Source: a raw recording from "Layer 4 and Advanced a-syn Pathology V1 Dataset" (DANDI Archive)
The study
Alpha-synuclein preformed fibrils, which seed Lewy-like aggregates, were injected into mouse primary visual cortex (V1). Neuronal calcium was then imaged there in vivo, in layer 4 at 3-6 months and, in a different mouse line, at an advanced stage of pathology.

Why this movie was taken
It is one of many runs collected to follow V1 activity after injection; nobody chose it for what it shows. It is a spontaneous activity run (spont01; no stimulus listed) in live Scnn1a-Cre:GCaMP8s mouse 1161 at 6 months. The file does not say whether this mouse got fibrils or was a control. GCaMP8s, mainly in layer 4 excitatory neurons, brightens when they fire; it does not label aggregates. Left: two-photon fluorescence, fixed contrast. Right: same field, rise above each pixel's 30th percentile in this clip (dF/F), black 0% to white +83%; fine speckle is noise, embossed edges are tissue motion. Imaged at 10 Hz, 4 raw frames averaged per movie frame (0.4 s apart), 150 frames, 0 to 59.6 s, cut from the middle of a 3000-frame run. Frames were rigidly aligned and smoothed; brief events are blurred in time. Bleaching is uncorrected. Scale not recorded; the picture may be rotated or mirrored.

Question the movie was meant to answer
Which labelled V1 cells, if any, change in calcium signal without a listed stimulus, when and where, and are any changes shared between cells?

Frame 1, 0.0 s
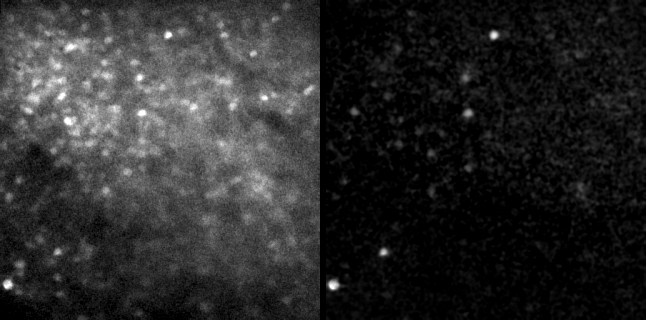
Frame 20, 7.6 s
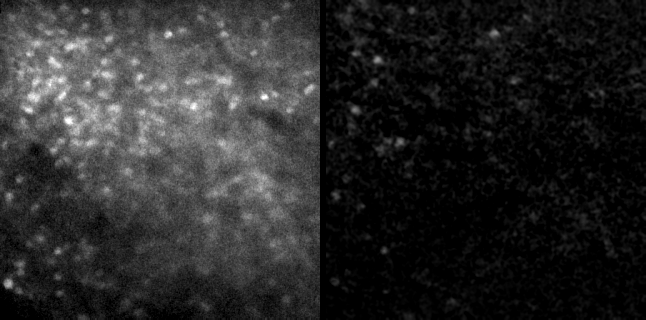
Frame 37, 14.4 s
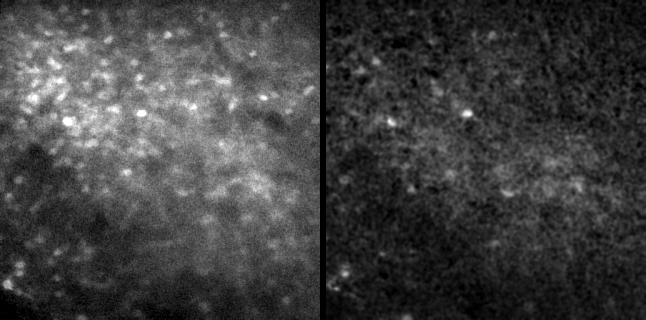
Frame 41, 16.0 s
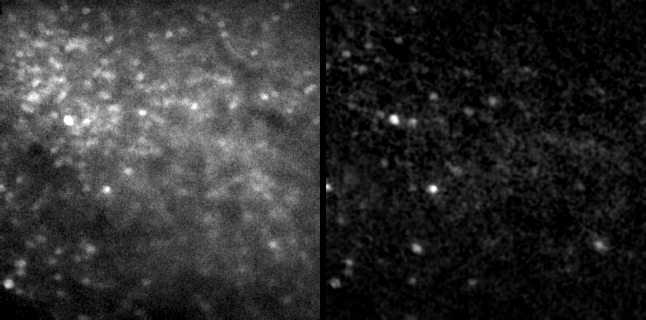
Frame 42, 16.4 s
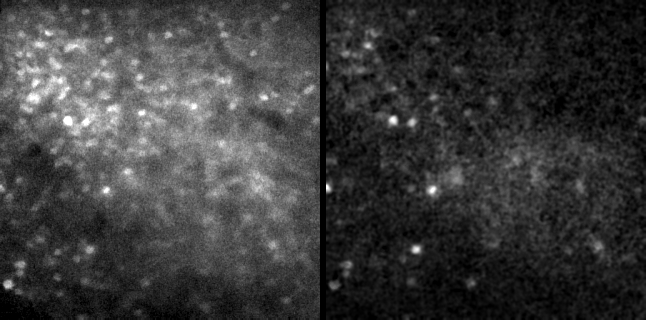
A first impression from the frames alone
A possible counter-set: neurons active when the scattered set is off and dimming when it switches on. Seen: the lower inner-pair cell is raised at 0.0 s. It is raised again at 13.6-15.2 s and nearly quiet by 16.0 s, just after scattered members switch on at 15.6 s. It is strong at 40.8-45.6 s and weak by 47.6 s, just after they return at 46.4 s. The upper neuron beyond the cluster is raised at 0-7 s and at 45.2-45.6 s, is not evident at 16-23 s, and has faded by 47.6 s. The notes describe these as separate fades or a single exchange of sets, not as the same cell dropping out at both onsets. Inference: two layer 4 ensembles may alternate through shared inhibition, or through opposite responses to arousal. A focal step could also do this, sharpening somata at one depth while defocusing others, so the sign of the relation bears directly on the focus question. Two onsets and two cells are few.

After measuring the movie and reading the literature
Weak hint of cells opposing a switching group
Two neurons said to go dark whenever a scattered group of cells switched on did not do so promptly at the first of only two switch-ons, but somewhat more cells than chance were dimmer while that group was active, which one minute of recording cannot tell apart from an ordinary change in the animal's state.

Tests that would decide this could not be run: the full 3000-frame run, a z-stack, and pupil or running alignment. What follows rests on two switch-ons in one minute.

A scattered group of cells switches together: five chosen members are silent, step on at 15.6 s, fade by about 26 s and return at 46.4 s. The reader proposed that two other neurons drop out each time.

Seen: both are real cells, bright when listed. But a prompt, unusual drop occurred in 1 of 4 cell-onset pairs, the upper neuron at 46.4 s (2nd percentile of all times). At the first switch the inner cell only dipped at 16.0 s with the surrounding neuropil, returned to 0.65 at 16.8 s in the display, and stayed at 0.21-0.29 after neuropil subtraction until 18.0 s. The upper neuron had mostly faded by 9-10 s. Neither correlation with the set beats shifted data (p 0.28 and 0.13; joint 0.21), and each is below 0.15 in more than half of set-off frames.

Against this doubt: both cells were lower 2-5 s after both onsets, p 0.017 against all time pairs, though 0.091 against pairs of the same spacing, and they correlate with each other (0.50). More ROIs than chance oppose the set: 20 of 193 distant ones (null max 17), 11 of 80 active distant ones (p 0.030), 11 of 72 unclipped ones (p 0.022). Eighteen are negative in both halves (p 0.03); keeping active cells only, p 0.13. The named two are not among them. A different group definition gives p 0.23, and some of the excess lies in inactive ROIs, which suggests baseline or neuropil change. The core was picked from the same clip.

The same field in a grating run shows no opposition, but the set does not cohere there either, so it is a weak test. Two of five other movies show an excess.

Focus is not favoured: static somata changed contrast by about 4%, in opposite directions at the two onsets. The inner cell's width did change (2.73 to 1.77 px), unresolved. Clipping compresses amplitudes, four-frame averaging is too short to matter, and the excerpt is short enough to create chance opposition between slow signals.

My reading (inference): coincidental bout endings for the two named cells, about 50%; an animal-state change with mixed cell signs, about 35%, which is known in visual cortex (PMC9512619). Competition through inhibition is untested. Injection status is not stated, so nothing bears on alpha-synuclein.

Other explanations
1. Broad state change (arousal, movement, eye state) raising some cells and lowering others: about 35%. For: opposed-ROI excess, 18 ROIs in both halves and near-silence at 17.6-21.8 s, on-off maps of the two epochs alike (r 0.60; 0.42 without the brightest pixels). Against: non-core activity is highest at 21.8-26 s (0.101) while the set is still partly on, and in the second epoch (0.024-0.047) is within the set-off range (0.025-0.078). No pupil or running in the record: untested.

2. Two competing ensembles through shared inhibition: about 7%. For: same excess. Against: named cells' declines not locked to onset, no repeat in the grating run (weak). Inhibition not measured: untested.

3. Focal step: about 8%. Against: 62 non-changing somata changed contrast by -4.4% and +4.0% at the two onsets, opposite signs, like off-off comparisons (-3.3, -2.5, 0.0%); shifts sub-pixel, template correlation 0.92-0.95 by window; U20 width 1.80-1.88 px bright, 1.74-1.87 dim. For: C90's measured width was 2.73 px at 42-46 s against 1.77 at 50-54 s, possibly clipping or a neighbour, not resolved; epoch-alike maps would also fit. No z-stack: the test this rival needs could not be run.

4. Neuropil, display and processing: the 16.0 s dip is field-wide in the right panel and largely goes in subtracted traces. C90 clips in up to 73% and (67,119) in up to 96% of ROI pixels in the left panel. Averaging four frames blurs timing by 0.4 s, too little to explain 2.4 s. The 600-of-3000-frame excerpt, with two epochs, can itself create an apparent negative relation between slow signals.

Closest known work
Nearest: PMC9512619 (passages opened). Spontaneous fidgets in mice; of 20,253 visual cortex neurons, Scnn1a mice included, 12% active (sustained), 13.9% phasic, 21.3% depressed. Same: mixed up and down excitatory cells with a non-visual event. Differs: recorded behaviour, many events. Left as new: at most a candidate group in one clip, with unknown behaviour.

PMC11015011 (passages opened): onsembles and offsembles in visual cortex. Same: paired on and off groups. Differs: visual stimuli, many trials.

PMC5030095 (passages opened): varied locomotion modulation in layers 2/3 and 4, not significantly different between layers. Differs: running recorded.

PMC10774145 (abstract only): photoactivated V1 ensembles suppress cells beyond 30 um; driven.

PMC7318612 (abstract only): correction of z-motion artefacts.

PMC8643497 (opening of abstract only): cortical dysfunction in alpha-synuclein mice; opening shows nothing on alternating sets.

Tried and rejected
Tests needed and not possible here: full 3000-frame correlation, z-stack, pupil or running alignment, a second spontaneous run of the same field (16239043 is a different field, r 0.09).

Correction after checking: my first draft called the relation not real and left out a check, where non-seed ROIs opposed to the set exceeded every shift at r<-0.4 (23, null max 22) and r<-0.5 (10, null max 9). A check separated proximity, activity and clipping, and the excess survived in part.

Results by test: r<-0.3 active and distant p 0.059; r<-0.4 0.030; r<-0.5 0.074; active non-seed 0.215, 0.104, 0.044; smoothed, automatic core 7 against null 95th 10, p 0.23; half-reproducibility r 0.47, p 0.07. Cells dropping at both onsets: 19, p 0.027 against all pairs, but same-spacing null 90th percentile 26.5. Median-subtracted analysis rejected, because subtracting a shared signal creates negative correlations. A check failed (software argument), replaced by a check. Positive control: the method finds the set (core-core r 0.70).

